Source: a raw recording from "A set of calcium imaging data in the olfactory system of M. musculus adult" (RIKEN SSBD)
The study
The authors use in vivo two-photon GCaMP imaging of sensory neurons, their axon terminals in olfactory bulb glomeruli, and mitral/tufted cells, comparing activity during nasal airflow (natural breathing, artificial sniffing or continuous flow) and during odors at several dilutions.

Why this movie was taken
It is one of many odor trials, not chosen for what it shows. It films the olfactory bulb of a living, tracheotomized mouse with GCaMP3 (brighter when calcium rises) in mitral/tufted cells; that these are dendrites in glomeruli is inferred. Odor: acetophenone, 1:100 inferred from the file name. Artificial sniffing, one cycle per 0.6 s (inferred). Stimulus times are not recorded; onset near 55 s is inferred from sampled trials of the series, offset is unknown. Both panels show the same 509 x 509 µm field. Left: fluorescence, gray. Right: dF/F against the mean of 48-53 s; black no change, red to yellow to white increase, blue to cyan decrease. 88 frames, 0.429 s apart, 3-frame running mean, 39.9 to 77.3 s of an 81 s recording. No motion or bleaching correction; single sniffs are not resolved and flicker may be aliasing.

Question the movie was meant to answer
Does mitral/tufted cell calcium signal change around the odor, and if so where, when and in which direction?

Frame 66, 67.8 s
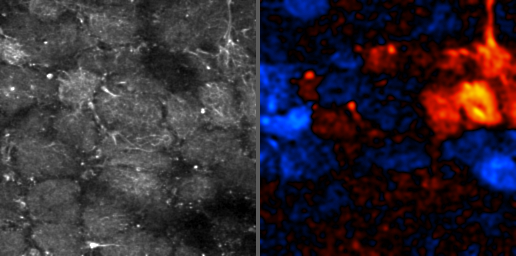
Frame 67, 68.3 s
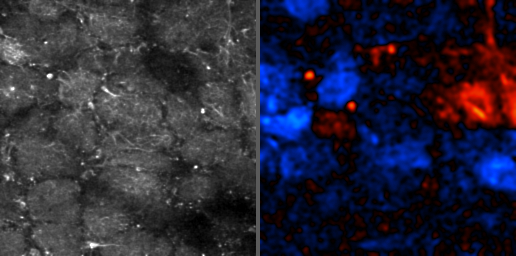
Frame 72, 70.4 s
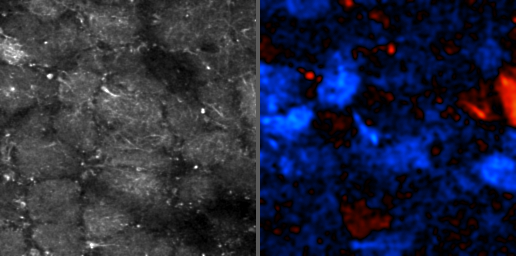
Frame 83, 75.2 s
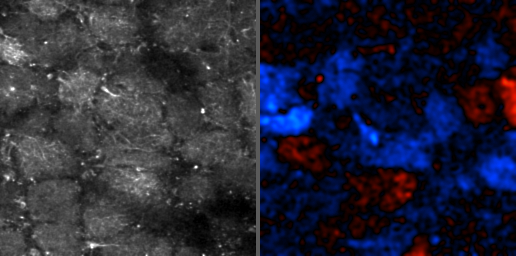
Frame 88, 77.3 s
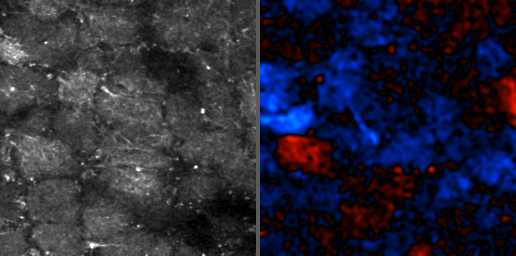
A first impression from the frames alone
A tuft gains calcium when its neighbours lose theirs: a candidate OFF response lasting about 9 s. Frames: this tuft is only moderately raised during the odor and weak by 62-67 s. As the oval glomerulus collapses (68.3-69.6 s) it brightens along a sharp border. It stays the highest signal in the field through about 73 s and fades slowly to 77.3 s. Slow clearance cannot produce a rise. Known: periglomerular and short-axon cells inhibit output cells, so losing odor drive can disinhibit them. Inference: its cells were held down by excited neighbours and released at offset, or its sensory input itself has an OFF component or responds to the airflow change at valve closure.

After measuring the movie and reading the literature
A patch brightens again when the odor stops
At the edge of the filmed part of a mouse's smell-processing brain region, one small patch of nerve-cell branches brightens a second time as its neighbours go quiet at the apparent end of an odor, and it does the same in a second recording.

What caused the rise cannot be tested here: there is no blank trial, no sensory-axon movie and no drug, and stimulus times are inferred. What can be seen is one tuft, in 2 of 2 trials of one field with one odor.

That much holds. A dendritic tuft cut by the right edge brightens as odor-driven glomeruli go dark. The grayscale signal climbs from +32% to +46% over baseline here and from +18% to +30% in the other trial, about twice the largest pre-odor step (7% and 6%). Pixels chosen in one trial rise in the other. Of 256 tiles covering the field, only two rise in both trials, both in this tuft, while 190 and 206 fall. A top-edge patch too small for the tiles also rises, by 31% and 21%.

Image processing does not explain it. The frame averaging blurs timing by under half a second, and the rise takes three to four seconds. Local shift stays within 0.1 pixel and quiet-corner structure is unchanged, though a small axial movement is not excluded. Scatter from fading neighbours has the wrong sign. The excerpt ends before the signal returns to baseline. The start is near 67 s, but fits allow one to two seconds either way, so its order relative to the neighbour's fall is unknown.

The first reader's picture needs trimming. The tuft responds strongly at odor onset, then sags to about half in both trials; it is not weak before the rise. One choice of pixels, the inner columns, rises no more than noise here (+7%), though it does in the other trial.

Release by quiet neighbours finds little support. Of four regions bordering the collapsing oval glomerulus, one exceeds its own baseline clearly in both trials. The glomerulus below recovers toward baseline and the ringed middle one ends at baseline. Wider release from inhibition, the tuft's own sensory input, cortical feedback and a lasting airflow change all remain open.

Pixels strong at onset are not those strong at offset: across trials they correlate between -0.29 and 0.33, though each map repeats (0.83-0.88 and 0.75). Separate dendrites or two overlapping structures would both give this, in about twelve pixels.

The kind of event is in print. The nearest paper I opened images the same signal with the same odor in awake mice and finds glomeruli active for seconds after offset (PMC13066794). Mitral and juxtaglomerular cells also show it. What is left is one more example, with onset and offset responses in one tuft, under artificial sniffing (inferred). The source paper could not be read.

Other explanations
The first three compete as causes; the fourth is a description compatible with any of them.
1) Sensory input with its own OFF or late component: about 0.25. Untested; needs sensory-axon imaging. 
2) Airflow change at valve closure through mechanosensitive input: about 0.2. Untested; no blank trial. A brief transient fits poorly with a 3-4 s rise, a maintained flow change would fit. 
3) Other or mixed (cortical feedback alone, intrinsic rebound): about 0.15. Untested. 
4) Different dendrites, or two glomeruli overlapping at the cut edge, carry ON and OFF: about 0.4. For: cross-trial ON-OFF pixel correlations are -0.29 to 0.33 over three ON windows, while reliabilities are 0.83-0.88 (ON) and 0.75 (OFF). Against: the tuft is about 12 pixels wide, ON in the earliest window may contain blur from the bright spot below, and the plateau map has reliability of only 0.50. 
5) Focus or lateral shift: under 0.05. Against it: shift up to 0.1 px, quiet-corner correlation unchanged, repeat in 2 of 2. Not excluded: a small axial movement locked to the trial. In its favour: sharpness near the edge falls to 0.78-0.80 from 64.5-67 to 70-73 s, but it matches baseline (1.00 and 1.03), as expected when active dendrites fade. 
6) Display or dF/F scaling: under 0.02; the rise is in the gray panel. 
7) Chance fluctuation: under 0.05.

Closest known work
Nearest: PMC13066794 (opened). Two-photon imaging of mitral/tufted glomerular dendrites in mice, acetophenone among the odors; glomeruli active after offset, for seconds; release from odor-evoked inhibition and cortical feedback proposed, mechanism left open. Same signal, odor and kind of event. Differs: awake, 5 s odor, GCaMP6f, ON and OFF anticorrelated across the population, whereas this tuft shows both. Left as new: one more example, with ON and OFF in one tuft, under artificial sniffing (inferred). 
PMC4219419 (opened): mitral cells occasionally show OFF responses; none in almost 1000 external tufted cell-odor pairs. 
PMC3578271 (opened): juxtaglomerular OFF cells whose latency follows odor duration. 
PMC3610170 (opened): sniff bursts at offset can produce apparent OFF responses in awake mice; artificial sniffing makes that unlikely here (inference). 
PMC8059884 (opened): glutamate onto these dendrites can rise slowly or outlast the odor; no OFF rise in the passages read. 
PMC11908152 (opened): acetophenone in mitral/tufted glomeruli; OFF not found in the passages read.
PMC7335155 (opened): sensory-axon mixture antagonism, acetophenone in panel; OFF not found in the passages read.

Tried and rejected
- Motion and focus, whole field and local: not the cause, small axial movement not excluded. 
- Pre-odor drift: smaller than the step. 
- Slow clearance, bleaching, scatter from the oval glomerulus: wrong sign. 
- Running mean of 3 frames (plus or minus 0.43 s): blurs timing, cannot create a 3-4 s rise. The excerpt ends at 77.3 s, so return to baseline is not seen. dF/F blur softens the border but the gray panel shows the step. The supplied 48-53 s baseline does not affect the sign of the step. 
- Simple neighbour release: 1 of 4 bordering regions only. 
- Bright streak in the oval glomerulus: rises slowly and outlasts it, no offset step in main, at most a small bump in trial 3 (0.77 at 68.2 s to 0.98 at 69.5 s). 
- My earlier ON-plateau correlations (0.85, 0.88) shared a baseline; across trials with separate baselines they are 0.50-0.83. 
- My earlier OFF mask was selected on the effect; replaced by cross-trial selection.

